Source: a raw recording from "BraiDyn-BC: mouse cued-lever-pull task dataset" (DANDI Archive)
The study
25 mice were imaged over 15 sessions while learning to pull a lever with the right forelimb within 1 s of a tone, and hold it, for water. The collection was made to relate cortex-wide activity to movement and to behavioural change during learning.

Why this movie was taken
It is one of many task recordings, an unselected excerpt from training day 1, and may be uneventful. The awake, head-fixed, water-restricted female mouse (VG1-GC#119, VGluT1-Cre::Ai162, 153 days old) expresses GCaMP6s in excitatory neurons; the signal is population calcium, not single cells. Dorsal cortex is seen through intact skull, olfactory bulbs at top, visual cortex at bottom, left hemisphere on the left. Left panel: blue-excited fluorescence. Right panel: blue minus violet dF/F against each pixel's 25th percentile, -5.2% (black) to +24.1% (white); some blood-flow signal remains on vessels. 199 frames, 0-59.4 s, nine raw frames averaged per frame (about 0.3 s), blurring fast events. Tones (0.2 s): 3.8, 18.9, 30.9, 39.7, 46.4, 51.2, 55.6 s; none rewarded, with too-short pulls after 18.9 and 46.4 s. Main pulls: 8.2, 12.2-15.2, 19.8-21.6, 25.3-26.9, 33.7-35.8, 41.2-42.7, 47.1 s, many with licks. Load-sensor movement is highest about 12-16, 20-28 and 48-50 s. Scale not recorded.

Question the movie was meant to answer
How, if at all, does activity across dorsal cortex vary with tones, pulls, licking and body movement?

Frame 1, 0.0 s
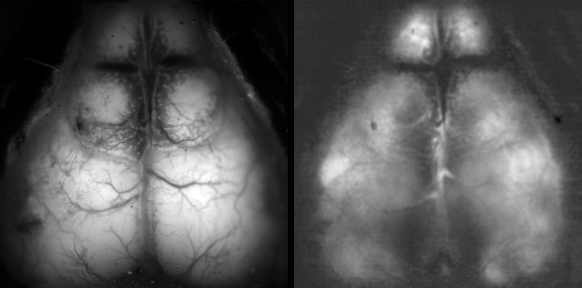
At this moment, before the first tone, the excitatory network of dorsal cortex is already broadly active in both hemispheres, at the end of a lever contact. Glutamatergic neurons in frontal motor, somatosensory, retrosplenial and visual areas exchange signals with each other and with thalamus. When they fire, calcium enters and GCaMP6s brightens. The sensor decays slowly and each pixel pools many cells and their processes, so the map shows recent population activity rather than spikes.

In trained mice, forelimb pulls typically engage motor and forelimb somatosensory cortex, while licking, whisking and posture changes spread activity much more widely. This session asks how much of that appears on day 1, when the tone probably has little learned meaning.

The lever record shows a pull at 0.0 s with licks until 0.2 s, so the clip opens inside a movement bout. Lateral cortex is raised most (about 17-20%), probably in face and whisker territory, with a compact patch on the left and a broader one on the right, plus a more anterior right focus; frontal, parietal and posterior cortex are raised less, and retrosplenial cortex is near baseline. Licking is therefore a likely source of the lateral signal. Both olfactory bulbs are strongly active, perhaps with sniffing. The bright midline sinus and its tributary veins probably carry residual blood-flow signal, not neuronal firing.

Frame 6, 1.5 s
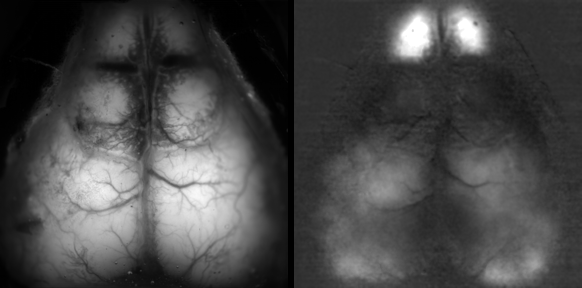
The excitatory network of frontal and lateral cortex is quieting after the pull and licks at 0.0 s, while the olfactory bulbs become more active. Frontal motor territory and the lateral patches, probably face and whisker cortex, fade over about a second to near baseline. That pace fits population firing dropping as licking stops, with GCaMP6s calcium decaying behind it.

The fall is not uniform. More medial parietal areas, probably limb and trunk somatosensory cortex, brighten on both sides to about 17-18% at 0.3-0.9 s before dimming, so activity shifts medially and posteriorly. Feedback from the limb and posture probably drives this, since load-sensor movement is above average in these two seconds. Posterior, probably visual, cortex stays raised on both sides. The bulbs' rise as cortex fades suggests a delayed olfactory drive, possibly sniffing after the movement.

The sinus loses most of its extra signal within about 0.3-0.6 s and nearby vessels turn dark, faster than the parietal signal fades, so it behaves as a separate vascular signal.

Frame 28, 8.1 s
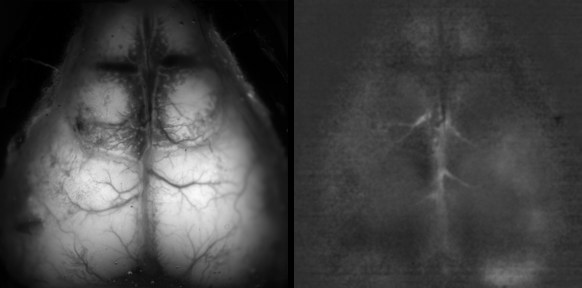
Dorsal cortex settles into a low-activity state and passes through the first tone without a broad response. The parietal, probably limb and trunk, signal fades by 2.7-3.6 s, as expected when firing drops and GCaMP6s calcium clears. Frontal and anterolateral cortex undershoot slightly first, to about 2-4% below baseline at 2.1-2.4 s, a mild pause after the opening movement. Weak lateral patches, probably face and whisker cortex, are present around the 3.8 s tone and slightly clearer at 4.5-4.8 s. They were already emerging as the tone began, so whisking or spontaneous activity could explain them as well as sound. The right posterior, probably visual, focus waxes and wanes throughout and shows no clear link to the tone.

The olfactory bulbs follow their own course, fading by 4.8 s, rising again to about 16% at 6.6 s and falling by 8.1 s while cortex stays quiet. This supports local drive, perhaps bouts of sniffing.

As the 8.2 s pull and licks begin, lateral cortex brightens faintly, more on the right. Left forelimb cortex, contralateral to the pulling limb, shows no distinct focus yet. The sinus and its tributaries brighten sharply before the tissue. Residual shift of the image is too small to produce this; in running mice, large draining veins of the sagittal sinus lose haemoglobin at movement onset (PMC11931294), which would let more fluorescence through.

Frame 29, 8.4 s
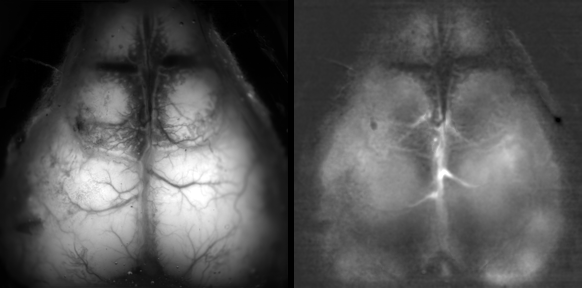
Excitatory populations in both hemispheres become active together within about 0.3 s, just after the 8.2 s pull and licks begin. GCaMP6s rises across lateral and parietal cortex, probably face, whisker and limb somatosensory areas, and more weakly in frontal and posterior, probably visual, areas. Retrosplenial cortex barely joins, rising only to about 3%.

The strongest parenchymal rise is in right somatosensory cortex, where the faint signal was already growing. Left forelimb cortex takes part only within a broad increase, so this is not a focal motor command to the right limb. A likelier source is the licking and body movement accompanying the pull, with sensory feedback through thalamus, callosal coupling and perhaps arousal recruiting both sides. The tone was over 4 s earlier, making a direct auditory response unlikely.

So fast a rise suits calcium better than slow, activity-driven blood flow. The newly sharp skull and vessel edges come from a very slight image shift, far too small to account for the tissue rise or for the sinus, whose flare is probably a fast vascular change.

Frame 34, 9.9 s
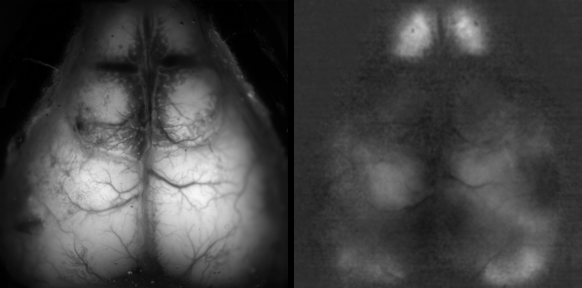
The pull-related bout sharpens and then ends: activity concentrates in parietal, probably limb and trunk, somatosensory cortex of both hemispheres, peaking around 9.0-9.3 s before fading steeply by 9.9 s. Peaking roughly a second after pull onset, these paired foci fit sensory feedback from limbs and posture, though slow GCaMP6s kinetics also delay the peak. Their near symmetry still argues against a command confined to the right forelimb. Frontal and lateral cortex fade first and the parietal foci last, so firing probably dropped widely but unevenly. A right posterolateral band and the posterior, probably visual, foci outlast most of the response.

Retrosplenial cortex stays at 1-3% throughout, so it largely did not join in.

The olfactory bulbs climb steadily from pull onset to a peak of about 20% near 9.6 s, some 0.3-0.6 s after the parietal peak, as cortex quiets. A lag of this kind fits sniffing that follows the movement, though that is a guess. The sinus flare has gone by 9.0 s, well before the parietal signal, supporting a separate vascular origin.

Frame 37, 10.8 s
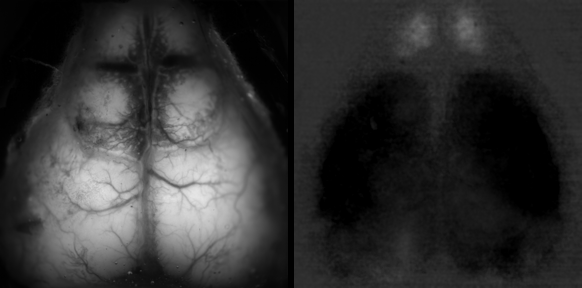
Excitatory activity in frontal and lateral cortex appears to drop below its usual resting level, going well beyond the end of the pull-related response. Lateral somatosensory territory falls first on both sides. Frontal motor cortex follows by 10.5 s, and by 10.8 s both areas sit far below their 25th-percentile baseline, at the display floor, so the true depth is hidden. The paired parietal foci and then the posterior, probably visual, foci also fade, while medial and posterior cortex darkens less.

The baseline is therefore not silence: the low state around the first tone still included ongoing firing. A likely explanation is a widely shared pause, as excitatory drive falls or inhibition rises after movement, with GCaMP6s calcium clearing. Vasodilation lagging the earlier activity could deepen the dip if blood absorption is incompletely corrected. The smooth regional pattern, which does not follow vessels, favours a tissue signal but does not exclude this.

The olfactory bulbs dim yet stay above baseline, again apart from cortex.

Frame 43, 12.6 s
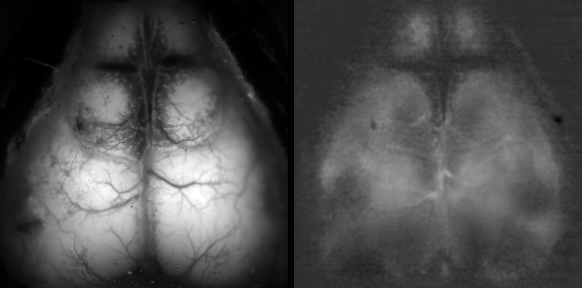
Dorsal cortex leaves its shared low state in a widespread, bilateral rise of excitatory activity that begins with the 12.2 s pull and accompanying licks, far from any tone. Sinus and veins flare most at 12.3 s, probably a fast vascular change at movement onset; by 12.6 s GCaMP6s has risen across frontal, lateral and parietal cortex, strongest in probable limb and trunk areas. As with the 8.2 s pull, both hemispheres join in, fitting licking, whole-body movement, sensory feedback and arousal better than a right-limb command. Posterolateral patches lag on both sides.

The low state was not uniform. At 11.4 s retrosplenial and medial frontal cortex, with posterior cortex, brightened briefly while lateral and parietal cortex stayed about 4% below baseline, then faded. Load-sensor movement was minimal, so this is probably a spontaneous network event; in lightly anaesthetized mice, default-mode-like networks tend to alternate with other networks at rest (PMC7869084). Paired posterior, probably visual, patches then sank to the display floor by 12.0 s. The abrupt recovery favours a neuronal pause over slow vasodilation, though movement may contribute.

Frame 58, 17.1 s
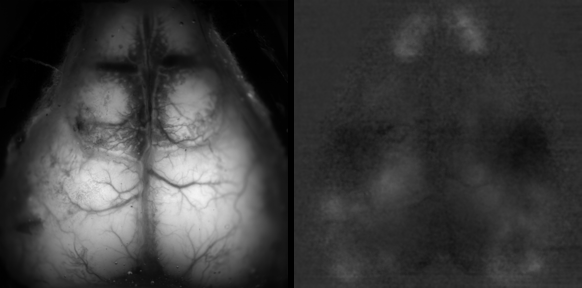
Somatosensory cortex stays engaged for about three seconds while the mouse pulls repeatedly and moves its body, then quiets as movement ends. Paired parietal foci, probably limb and trunk areas, sharpen by 13.2 s and persist through 15.6 s, as expected if repeated sensory feedback replenishes GCaMP6s calcium. Frontal cortex is more transient: it fades by 14.1 s, joins a second broad rise at 15.0 s with the 14.8-15.2 s pull and a lick, then returns to baseline by 16.2 s. The sinus flares again with that rise and is dark by 15.6 s; the earlier pulls at 13.1 and 14.1 s, without recorded licks, bring no such flare and little frontal rise.

The response is bilateral through 15.6 s, but it ends unevenly: from 15.9 to 17.1 s the left parietal focus stays about 4-6% above the right. This could reflect right-limb feedback, yet the right posterolateral band stays strong at the same time, so it is not a simple left-hemisphere bias. Posterior, probably visual, patches outlast frontal activity. By 17.1 s frontal cortex is near baseline while anterolateral cortex is below it, so post-movement suppression recurs in a different regional order.

The olfactory bulbs become strongly active by 13.5 s and stay so to 16.2 s, then fall, so here they largely track the bout. Sniffing may accompany movement.

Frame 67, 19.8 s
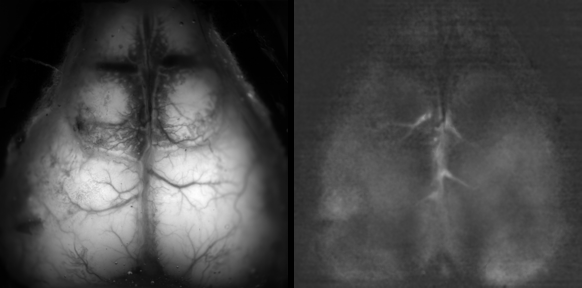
Somatosensory cortex recovers from its post-movement low and then passes through the 18.9 s tone without an added response. The suppressed lateral areas return toward baseline by 18.0-18.6 s, while paired posterolateral patches, probably whisker cortex, strengthen and the posterior, probably visual, foci persist. The posterolateral patches rise before the tone and fade from 19.2 to 19.5 s, so whisking or spontaneous shared activity explains them better than sound. Auditory cortex lies at or beyond the lateral edge of this view, so a local response there could be missed.

The olfactory bulbs fall abruptly by 17.4 s and dip slightly below baseline by 18.0 s, consistent with reduced sniffing.

At 19.8 s, as the next pull and licks begin, activity spreads across lateral and parietal cortex in both hemispheres, broader on the right, while most frontal cortex remains weak. This again resembles movement-related recruitment. The pull follows the tone by about 0.9 s, but similar untriggered pulls make a learned reaction uncertain. The simultaneous sinus flare again probably reflects a fast vascular change.

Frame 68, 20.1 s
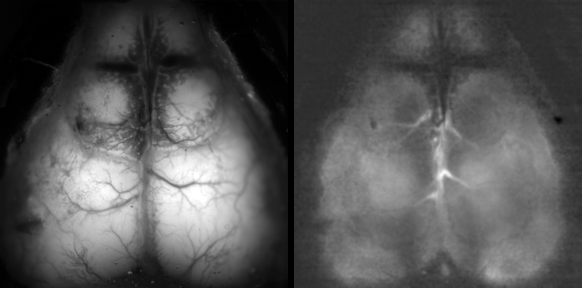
Excitatory activity spreads across most of dorsal cortex within about 0.3 s of the 19.8 s pull, as the start in lateral cortex becomes a bilateral response. GCaMP6s rises in lateral and parietal cortex, with paired foci in probable limb and trunk areas, and extends into lateral frontal and posterior, probably visual, cortex. Medial frontal cortex and parts of medial posterior cortex near the midline rise less. This recalls the 8.4 s recruitment. It again fits licking, body movement, sensory feedback and arousal better than a command to the right forelimb, since the left parietal focus has a clear counterpart on the right.

The olfactory bulbs begin to brighten along with cortex, further support for sniffing or arousal accompanying movement. The tone ended about 1 s earlier, so a delayed contribution cannot be excluded, but untriggered pulls evoked similar patterns. The sinus and its tributaries also brighten further, probably a vascular change; image shift is too small to inflate the tissue rise.

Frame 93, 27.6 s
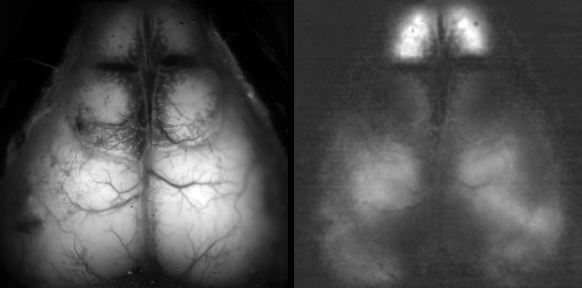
Somatosensory cortex stays active for about seven seconds, including the gap between the pulls ending at 21.6 s and beginning near 25.3 s. The paired parietal foci, probably limb and trunk areas, remain bright at 22.5 and 24.0 s while load-sensor movement is high. Sustained activity therefore follows body movement better than lever pulling, probably through continuing sensory feedback. In the gap the left focus becomes brighter and more compact than the right (about 24 against 17% at 23.4-23.7 s), the strongest lateral bias so far, but its timing does not tie it to a right-forelimb pull.

Frontal cortex is again transient: it dims by 22.5 s, leaving weak medial patches, then rejoins a broad rise at 25.2 s around the 25.0 s licks and 25.3 s pull onset. The sinus flares with that rise and more weakly at 21.6 s, during a pull while frontal cortex is quiet, but not during the sustained movement between pulls. It therefore follows lever or lick movements rather than cortical activity, as a brief vascular response would.

The olfactory bulbs stay active throughout, dipping to about 12% at 24.6-24.9 s, consistent with prolonged sniffing. By 27.6 s parietal activity is declining, with the right posterolateral band still prominent and no deep post-movement suppression yet.

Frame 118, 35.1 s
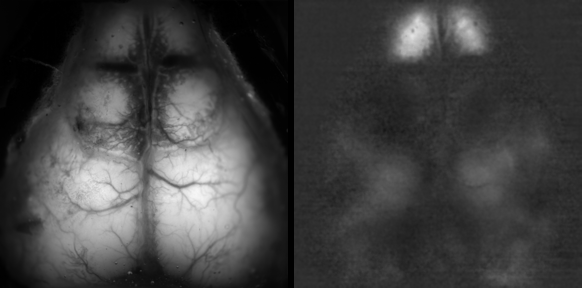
Dorsal cortex returns to its quiet state once the long movement bout ends, passes through the 30.9 s tone without a broad response, then is recruited again by a pull. Parietal activity falls to near baseline by 28.8 s, without the deep frontal and lateral suppression seen at 10.8 s, so a rebound pause does not follow every bout. Instead, left posterior, probably visual, cortex dips locally at 30.0-30.6 s, to the display floor at 30.3 s, while part of its right counterpart stays raised, a brief break in the usual symmetry.

Lateral patches, probably face and whisker cortex, appear before the tone and keep growing to about 7-8% on the left by 31.8 s; a small sound contribution is possible, but whisking would suffice. Retrosplenial cortex rises briefly at 32.1-32.4 s.

The olfactory bulbs, slightly below baseline at 32.1-32.7 s, rise from 33.0 s to about 13% by 33.6 s, ahead of the 33.7 s pull, with weak midline frontal activity. Sniffing or preparation before the approach is one guess. Cortex and sinus follow from 33.6 s, as licking and the pull begin, and both hemispheres are broadly recruited by 33.9 s. That pull ends at 34.1 s. By 35.1 s only weak parietal foci and strong bulbs remain, so the cortical response fades within about a second of release.

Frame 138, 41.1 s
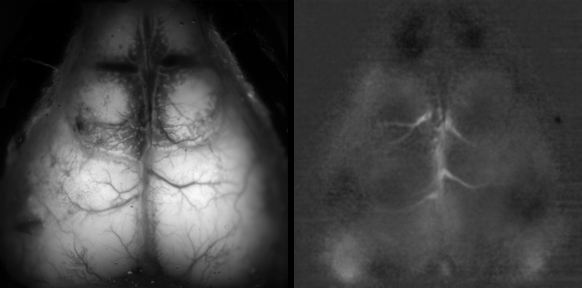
Dorsal cortex dips, answers a second brief pull, then enters a longer low state. At 35.4 s, 1.3 s after the previous pull ended, frontal and lateral cortex are about 3% below baseline, another post-movement pause. With the 35.8 s pull, frontal, parietal and posterior, probably visual, areas brighten modestly on both sides (parietal about 6-7% at 36.0 s). No lick was recorded with this pull, and it recruits lateral cortex and the sinus hardly at all, so a brief lever movement alone appears weakly effective here.

By 37.2 s lateral somatosensory cortex is well below baseline while the olfactory bulbs stay active; the bulbs follow, dipping below baseline by 38.4 s. Frontal cortex then brightens, and retrosplenial cortex reaches about 6% by 39.0 s as visual and parietal areas stay low. This midline rise resembles 11.4 s and precedes the 39.7 s tone, so it is probably spontaneous network activity. At 40.2 s, after the tone, frontal and lateral cortex are dimmer and visual cortex sits at the display floor, with no broad excitatory tone response.

At 41.1 s, in an interval that includes the 41.2 s pull onset and licks, visual cortex has swung above baseline, more on the left, and frontal cortex partly recovers. Arousal or movement onset could drive this. The sinus flares while cortex is only weakly active, again separating its signal from neuronal firing.

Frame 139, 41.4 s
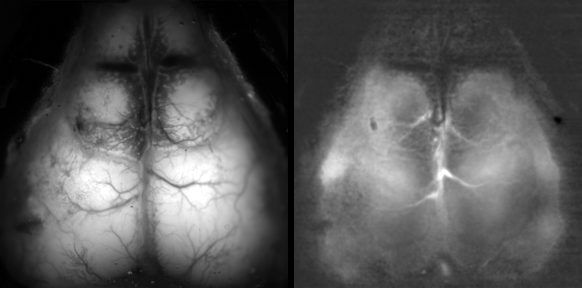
Excitatory populations in frontal, lateral and parietal cortex of both hemispheres are recruited within about 0.3 s, just after the 41.2 s pull and licks begin, ending the preceding low state. As at 8.4 and 20.1 s, the paired parietal signals, probably limb and trunk areas, fit movement and sensory feedback better than a command to the right forelimb.

The strongest parenchymal rise is a compact left lateral focus (about 19%, against 11% on the right), probably face or whisker cortex. The recorded licks make face movement a likely drive. Image shift is too small to create this focus. A dark spot in left frontolateral territory stands out because the surrounding tissue brightens; it is probably a fixed unresponsive feature.

Visual cortex contributes little: its paired foci, up sharply at 41.1 s, hold at about 5-6% as somatosensory cortex rises well past them, so they stand out less rather than switching off. The olfactory bulbs only recover toward baseline, lagging cortex. The tone began 1.5 s before this pull, so a late reaction remains possible but unproven.

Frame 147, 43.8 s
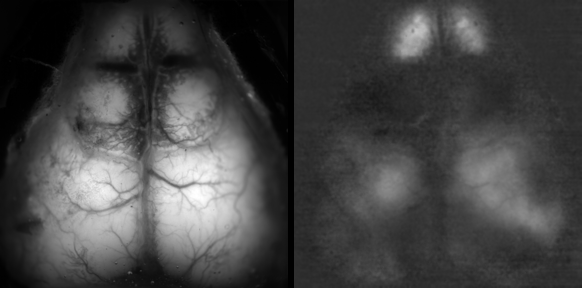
Somatosensory cortex peaks about 0.5-0.8 s after the 41.2 s pull began, then activity withdraws from frontal and lateral cortex first. At 41.7-42.0 s both parietal foci, probably limb and trunk cortex, reach about 22-24%, with only a marginal left lead at 41.7 s that is gone by 42.0 s. From 42.3 s the right side is broader and stronger, together with the right posterolateral band, fitting continuing whisker or body input. The hemisphere opposite the pulling limb is therefore not preferred here; the response looks like shared movement feedback.

After the second, shorter pull ends at 42.7 s, frontal cortex fades, slightly below baseline on the left by 43.5 s, while parietal signals decay slowly. The olfactory bulbs lag cortex by about a second, peaking near 42.6-42.9 s, perhaps with sniffing.

The left lateral focus outlasts the sinus flare, favouring neuronal activity in that focus.

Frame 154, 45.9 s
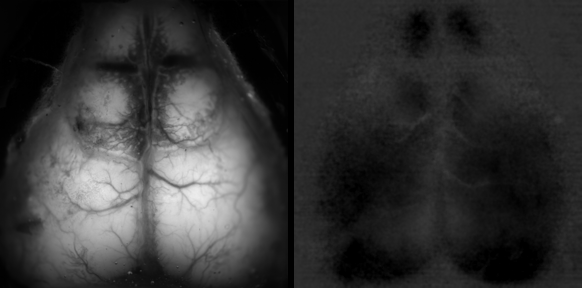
Dorsal cortex slides into another shared low state after the pull and before the 46.4 s tone, so sound cannot have triggered it. The parietal foci, probably limb and trunk cortex, collapse by 44.4 s as feedback from the movement presumably ends and GCaMP6s calcium clears. Paired lateral patches, probably face or whisker cortex, brighten briefly at 44.4 s, and a weak left frontal patch near the midline follows at 45.0-45.3 s. Local activity therefore continues while the larger response ends; whisking is one guess.

Visual cortex leads the suppression, reaching the display floor on the left at 45.0 s and on both sides by 45.3 s. Lateral and parietal cortex sink more slowly, a different order from 10.8 s. Retrosplenial cortex stays near baseline, with a faint rise at 45.6 s, a weaker form of the midline-lateral opposition.

The olfactory bulbs fall from strong activity to below baseline within about 1.2 s, perhaps as sniffing stops. Slow blood-volume changes may deepen the cortical dip.

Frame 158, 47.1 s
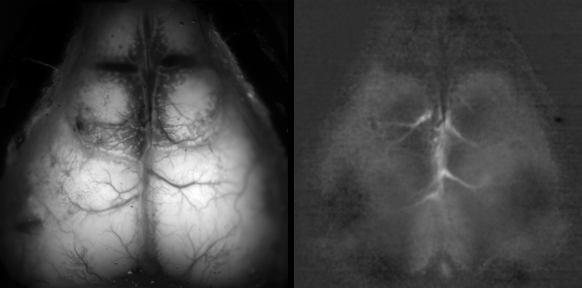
Dorsal cortex leaves its low state in two steps: a midline network rises first, then frontal and parietal areas join as the 47.1 s pull and licks begin. Visual cortex starts recovering at 46.2 s, before the 46.4 s tone. Paired retrosplenial strips then strengthen to about 3-4% at 46.5-46.8 s, while lateral somatosensory cortex stays 2-4% below baseline. This midline-lateral contrast is much like those at 11.4 and 39.0 s. Its timing allows a tone contribution, but those earlier events began without a preceding nearby tone, so spontaneous network activity would suffice.

At 47.1 s, GCaMP6s rises moderately in both hemispheres, broader in right parietal cortex, again without a distinct left forelimb focus. Posterolateral, probably whisker, areas remain low on both sides. The pull follows the tone by 0.7 s, yet one such pairing cannot show a learned response. The olfactory bulbs only recover toward baseline. The sinus and veins brighten abruptly ahead of the tissue, again probably a fast vascular change at movement onset rather than displacement.

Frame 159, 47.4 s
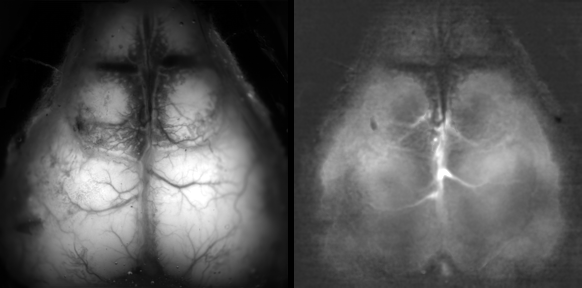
Somatosensory and lateral frontal cortex of both hemispheres are now strongly recruited, within about 0.3 s of the modest rise at the start of the 47.1 s pull and its licks. GCaMP6s climbs most in parietal cortex, probably limb and trunk areas, and along both lateral margins, probably face or whisker cortex. The posterolateral, probably whisker, areas that were still suppressed now rise too. Medial frontal cortex stays weaker. The retrosplenial strips rise only slightly further and no longer stand out, so the midline-lateral contrast ends because lateral cortex catches up, not because the midline network shuts down.

Left parietal cortex has joined the right, but with no focus confined to left forelimb cortex, so licking, movement, sensory feedback and arousal again fit best. The strongest load-sensor movement comes only from about 48 s, so early movement or preparation may contribute. The olfactory bulbs rise only weakly, again lagging. The sinus brightens further, probably through a vascular change; the image shift is too small to inflate the tissue rise noticeably.

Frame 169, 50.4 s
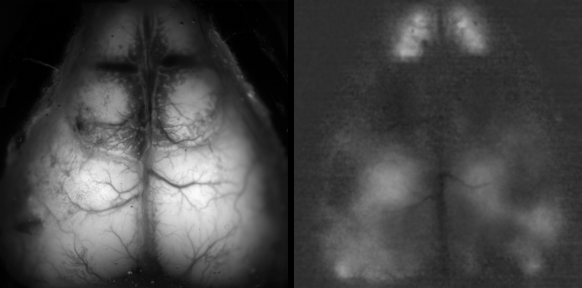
Somatosensory cortex peaks as the strongest body movement begins, stays active through it, then quiets as it ends around 50 s. Paired parietal foci, probably limb and trunk areas, are brightest at 48.0-48.6 s (about 20-23%) and persist to 49.8 s, again fitting continuing sensory feedback rather than the brief pull, which ended at 47.7 s. The left focus is about 3% stronger at 48.6-49.2 s, but well after the pull, so it is weak evidence for right-forelimb drive.

Frontal cortex withdraws by 48.9 s, except for a right medial patch that brightens at 49.5-49.8 s without an equal left counterpart. Right posterolateral, probably whisker, cortex peaks at the same time; whisker motor and sensory areas working together is one guess. The olfactory bulbs surge by 48.0 s and stay high, perhaps with sniffing.

By 50.4 s all these signals have dropped, and frontal cortex is near or slightly below baseline. The sinus flare is gone at 48.0 s and only weakly recurs at 48.3 s, with no pull or lick recorded, while tissue stays bright, supporting neuronal calcium.

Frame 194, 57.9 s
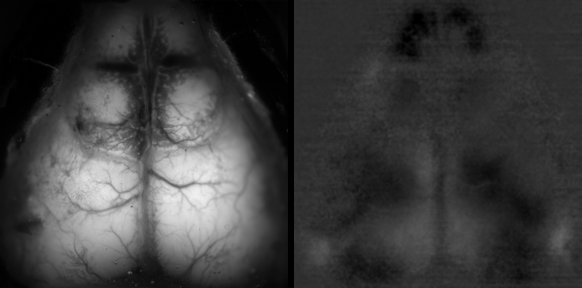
Dorsal cortex passes from movement-related activity into a low state in which the midline network stays relatively active. Right visual cortex first drops alone to the display floor at 50.7-51.0 s while the left stays near baseline. At 51.3-51.6 s, within about 0.4 s of the 51.2 s tone and with no pull or lick recorded, GCaMP6s rises modestly (about 3-7%) in both hemispheres, including frontal cortex that was low at 50.4 s. This is the best candidate yet for a broad tone response, perhaps through arousal, but a small movement could explain it and part of left frontal cortex was already rising.

By 52.8 s this activity has gone. From 53.7 s paired retrosplenial strips and left visual cortex brighten while right visual cortex stays suppressed, so visual areas can decouple across hemispheres. At 55.8 s, just after the 55.6 s tone, visual cortex rises briefly on both sides while the rest of cortex declines. Other tones lacked a consistent visual response, so chance is possible; elsewhere, sound-evoked activity in visual cortex was explained by small body movements (PMC9905016).

By 57.9 s parietal, probably limb and trunk, cortex is below baseline on both sides beside a relatively raised midline, with load-sensor movement minimal, favouring an internal network state. Small posterolateral foci emerge. The olfactory bulbs stay suppressed from 54.0 s, consistent with reduced sniffing.

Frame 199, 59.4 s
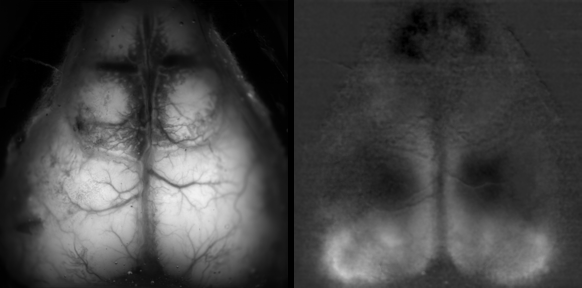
Visual cortex of both hemispheres switches from suppression to strong activity within about 0.3 s, more than 3 s after the last tone and with no pull, lick or appreciable load-sensor movement recorded. Until 58.5 s it stays low, deeper on the right, beside raised retrosplenial cortex. That contrast weakens at 58.8 s; at 59.1 s GCaMP6s jumps across posterior cortex to about 10-15%, strongest in curved lateral bands, perhaps higher visual areas, and brighter on the left. Retrosplenial strips rise too, while probable limb and trunk cortex stays about 2% below baseline and frontal cortex brightens only faintly. The response largely persists at 59.4 s.

Visual areas can therefore side with either midline or somatosensory networks. Rebound from suppression, an arousal shift or unrecorded visual input could explain this; a weaker swing at 41.1 s coincided with pull onset, so the triggers may differ. The sinus stays dark and the olfactory bulbs low, unlike in most movement bouts. Sharper vessel edges reflect a slight displacement, but it is far too small to make the response, and the confined regional pattern favours neuronal calcium.

